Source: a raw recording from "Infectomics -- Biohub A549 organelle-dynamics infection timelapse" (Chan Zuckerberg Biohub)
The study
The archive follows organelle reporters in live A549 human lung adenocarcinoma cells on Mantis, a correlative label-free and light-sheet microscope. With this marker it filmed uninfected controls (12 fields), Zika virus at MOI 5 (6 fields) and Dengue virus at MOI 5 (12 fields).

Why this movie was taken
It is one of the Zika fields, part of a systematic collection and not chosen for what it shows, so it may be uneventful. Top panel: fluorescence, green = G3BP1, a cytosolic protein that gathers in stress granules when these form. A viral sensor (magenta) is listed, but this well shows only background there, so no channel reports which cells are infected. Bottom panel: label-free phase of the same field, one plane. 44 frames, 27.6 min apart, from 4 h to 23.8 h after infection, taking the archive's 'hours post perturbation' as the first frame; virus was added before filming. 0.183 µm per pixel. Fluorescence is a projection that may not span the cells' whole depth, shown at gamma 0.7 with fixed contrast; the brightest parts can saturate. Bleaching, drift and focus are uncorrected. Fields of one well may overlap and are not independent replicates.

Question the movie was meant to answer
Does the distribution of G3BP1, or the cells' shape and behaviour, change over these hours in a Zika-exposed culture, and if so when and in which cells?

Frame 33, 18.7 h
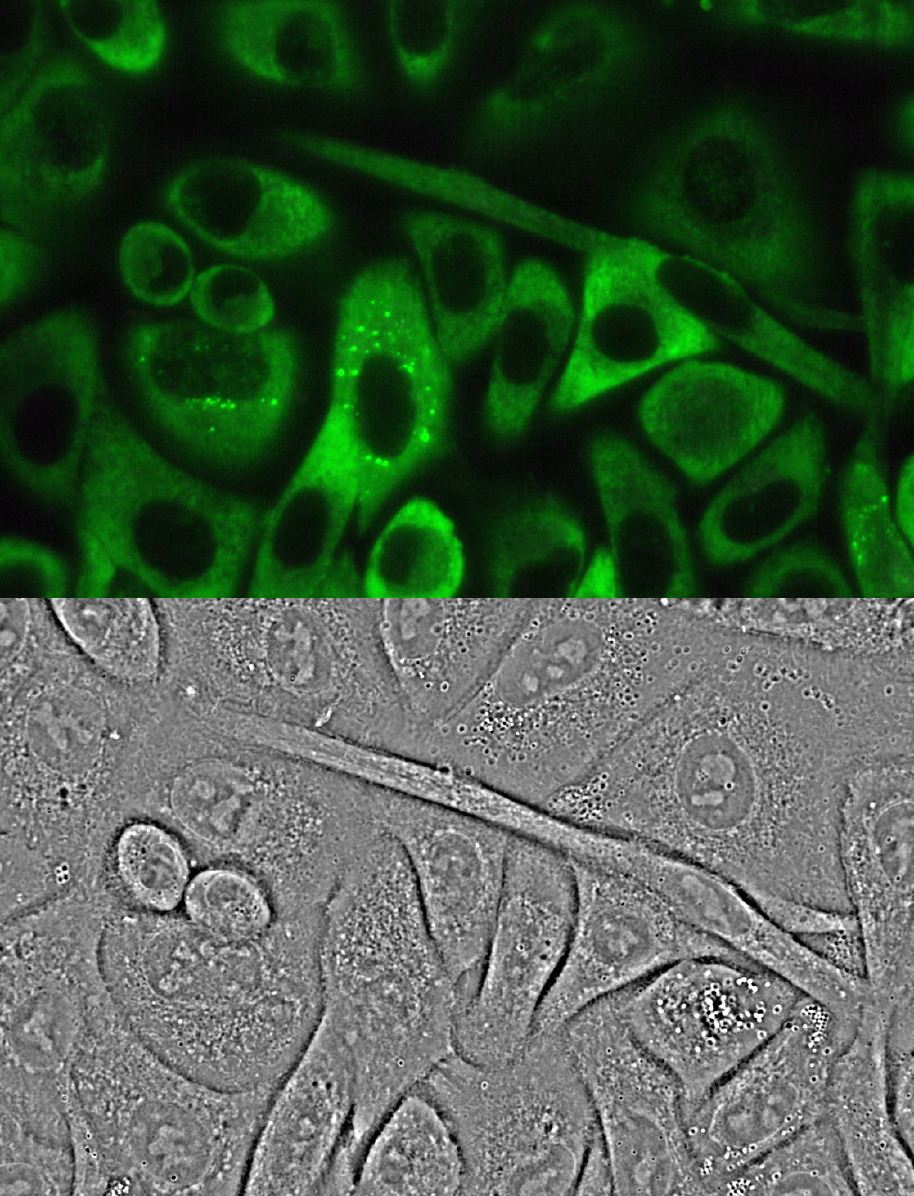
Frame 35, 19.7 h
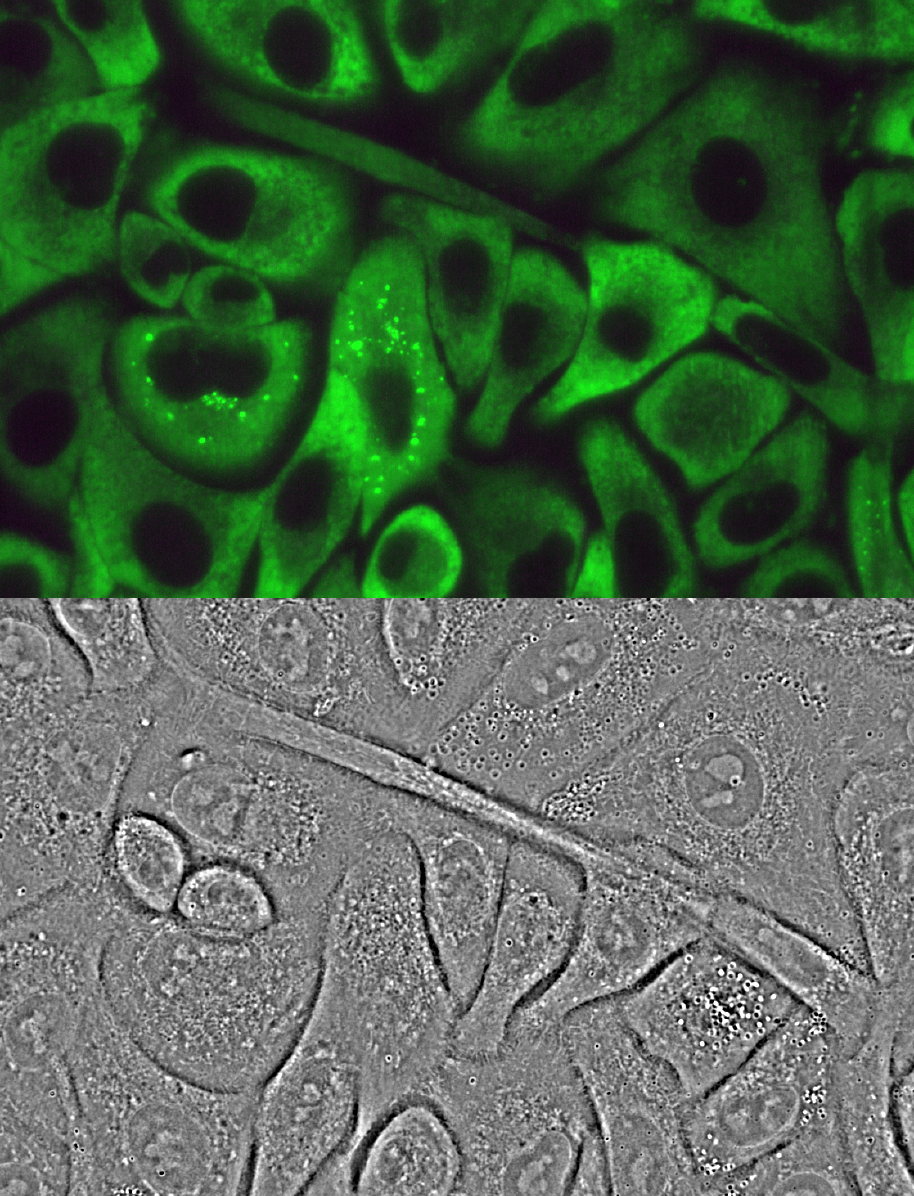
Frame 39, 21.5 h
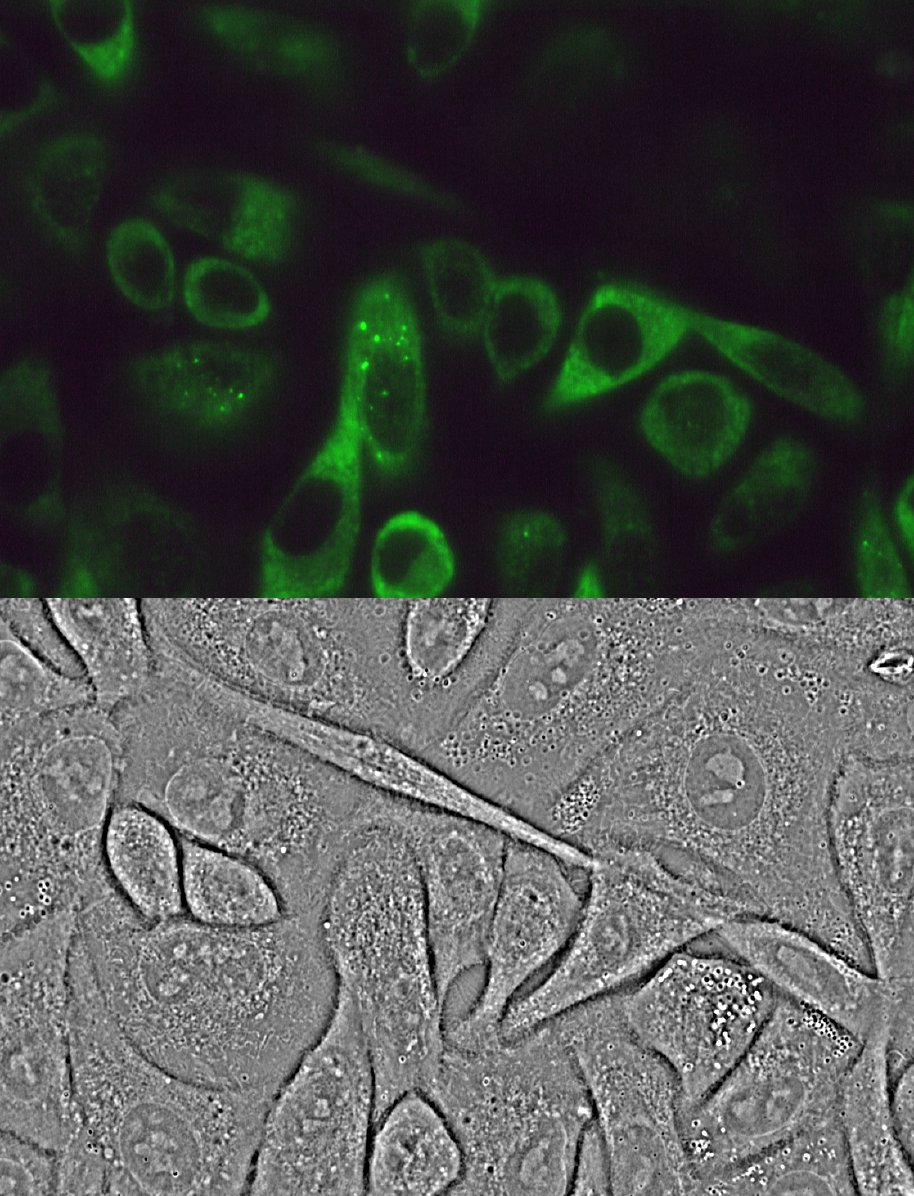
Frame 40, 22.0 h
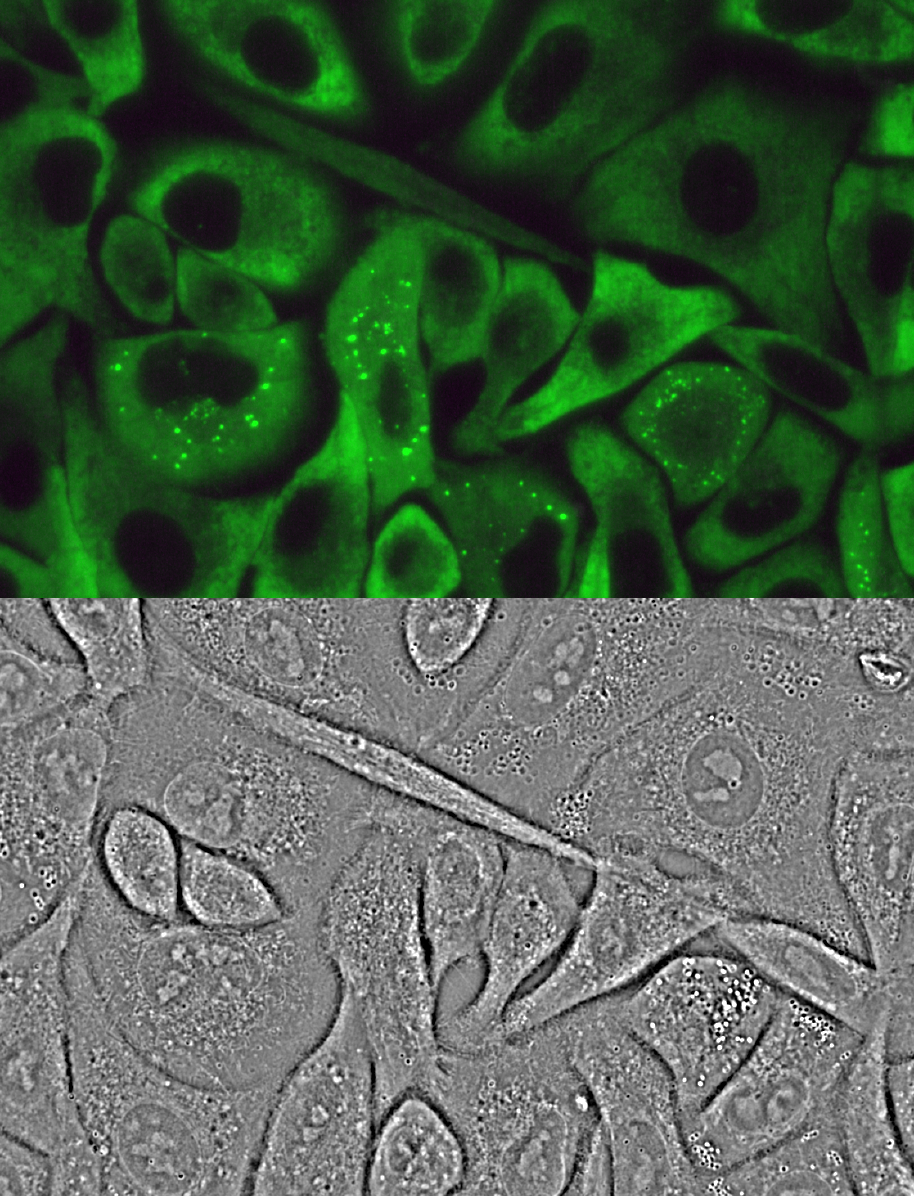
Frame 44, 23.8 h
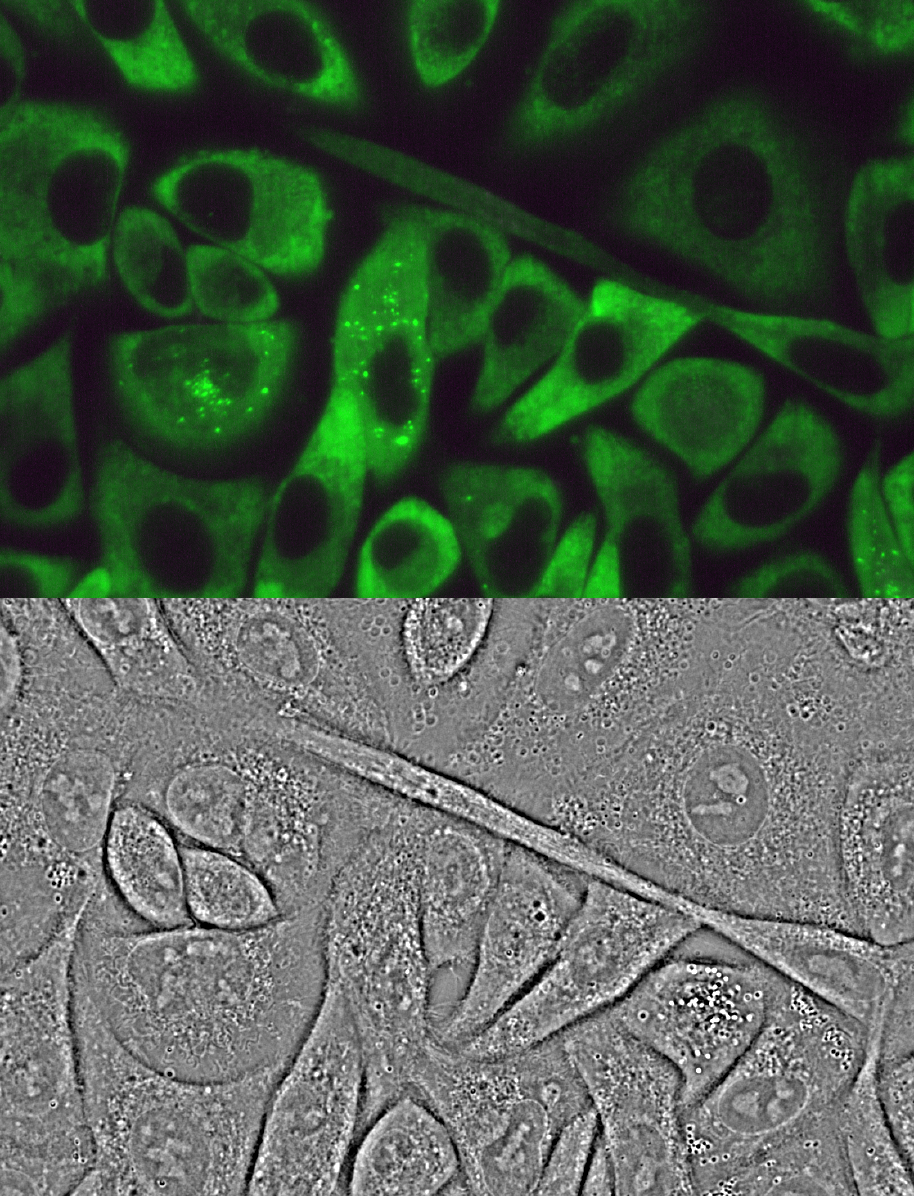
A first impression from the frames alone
A late wave of granules is short-lived, unlike the early sustained responses. Seen: fine puncta appear by 21.0 h in one cell and by 22.0 h in the other. Both sets fade over the next frames and are nearly gone by 23.8 h, while the first two cells keep bright granules in the same frames. Inference: cells may enter either a locked or a pulsed stress state, depending on viral load, eIF2α feedback (GADD34) or viral antagonism of granules. The pulse brackets the 21.5 h focus disturbance, so a brief physical perturbation is a rival cause.

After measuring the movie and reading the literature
Two virus-exposed cells make granules that soon fade
In one Zika-exposed field, two of five granule-forming cells made bright G3BP1 granules about 21 to 22 hours after infection and lost nearly all of them within two to three hours, while the three others still had theirs when filming ended.

What could not be tested comes first. No marker shows which cells are infected, no pathway was measured, and five responding cells, three still granular when the film ends, cannot show two kinds of stress response. The claim kept is narrow: in this field, 2 of 5 responders formed G3BP1 granules and lost nearly all of them within about two to three hours, while 3 of 5 still had theirs.

Stress granules are clusters of stalled messenger RNA and protein that form when translation is shut down. In the broad dim cell, strong puncta rise from 0 at 20.6 h to 20 at 21.0 h, then 13, 10, 4, 5 and 1 by 23.8 h, leaving out one defocused frame. In the droplet-filled cell they rise to 27 at 21.9 h, then 17, 16, 7 and 0. Two cells that responded at 14.6 h still have 34 and 22 puncta at the end, although one had halved. The images agree.

Could the projection have produced it? It may miss granules lying deeper, and the last frame is shallower. But frame 43 has a lit area like frames 38 and 40 while counts are already far lower, and neighbours keep granules in the same frames. Focus may exaggerate the final loss, and in the broad cell a coarser measure had not returned to baseline.

Elsewhere, two cells in a Dengue well had brief episodes, one only partly resolved by the end and both overlapping some defocus. One control movie showed none. I identified no clear brief episode in three other Zika fields from the same well, which were not scored cell by cell; some of their late-starting granules lasted to the end. That counts against lateness meaning brevity.

The best explanation, an inference, is a short bout of the PKR-eIF2α response ended by feedback or viral antagonism. Timing fits: phospho-eIF2α in Zika- and Dengue-infected A549 cells rises after 12 h and peaks at 24 h. RNase L bodies and bystander granules remain open. A physical disturbance is not excluded for the droplet-filled cell, since three onsets across fields cluster around frames 39-40, but the broad cell started before it.

The archive record reports no granule result. The nearest print is the live form-and-dissolve behaviour described for hepatitis C virus in a review. What remains new is small: durations in two cells of a Zika-exposed A549 culture. Longer films, full-depth stacks, and staining for PABPC1, phospho-eIF2α and viral RNA would decide.

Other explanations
1. RNase L-dependent bodies instead of, or replacing, stress granules (about 20%). For: A549 cells form small G3BP1-positive bodies after dsRNA, and RNase L shrinks stress granules (PMC7008361). Against: here puncta vanish or nearly so. Not separable with G3BP1 alone.
2. Paracrine granules in uninfected bystanders (about 10%). For: assembly in about 10 min and loss within 20 min of stimulus removal (PMC8976915). Against: single cells respond at different times; shown for feline calicivirus, not flaviviruses. Infection status untested here.
3. Physical disturbance near 21.5 h (about 10% as sole cause). For: the fifth cell, one Dengue cell and a Zika 000000 region all start around frames 39-40, and the right-edge cell starts about frame 33, some 1.5 h after the frames 29-30 defocus. Against: the fourth cell starts before frame 39, a Dengue cell starts at frame 33, and the two late cells did not respond to the frames 29-30 event. The control field had no comparable defocus at these times, so it does not test this.
4. Projection or focus artefact (about 5%). For: projection may miss depth; frame 44 shallower. Against: comparable frames 38, 40 and 43; neighbours keep granules in the same frames.

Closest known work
Nearest: PMC12472450 (opened, passages), a review describing Ruggieri 2012: live imaging of HCV-infected, IFN-treated cells over 72 h in which granules form and dissolve, PKR-dependent, with oscillation in several other virus infections and few Dengue-infected Huh-7 cells showing granules. Same: transient granules in single cells. Differs: virus, cell type, interferon, repeated cycles. The primary paper was not opened. What is left as new: individual durations of about 2 h in two cells of a Zika-exposed A549 culture.
PMC10653888 (opened, passages): Zika/Dengue in A549, PKR-dependent phospho-eIF2α after 12 h, peaking at 24 h. Same cells, viruses, times. Differs: fixed or population assays; no granule lifetimes in the passages read.
PMC13497286 (opened, passages): live G3BP1 imaging of MHV and SFV; granules form then dissolve. Differs: viruses, cells, average counts.
PMC7008361 (opened, passages): RNase L bodies after poly(I:C), including A549. Differs: no flavivirus in the passages read.
PMC8976915 (opened, passages): fast-dissolving paracrine granules. Differs: calicivirus.
PMC6613768 (opened, passages): Zika disrupts arsenite-induced granules. Differs: no live lifetimes in the passages read.
PMC5531678, PMC11236161 (abstracts) and PMC8857493 (abstract): flavivirus suppression or disassembly of granules.

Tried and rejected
A loose count was swamped by texture. A difference-of-Gaussians fraction separated the fifth cell (3.00% at frame 40, 0.60% at frame 44) but poorly the fourth, whose ellipse includes dark surroundings. A stricter isotropic detector replaced both.
Not supported as full explanations: defocus as cause of the fade; bleaching; the frame 39 disturbance as cause of the fourth cell's onset; division or death of the two cells (none seen in phase); late onset always meaning short life.
Grid-tile counts were only a guide: cells move and blebbing cells add false puncta. The single-frame rise at upper right in the main movie (10 at frame 34) matches floating bright spots there, not a cell episode.
Not done: cell-by-cell lifetimes in all fields, the two other control movies, the fifth Zika field, full-depth stacks.

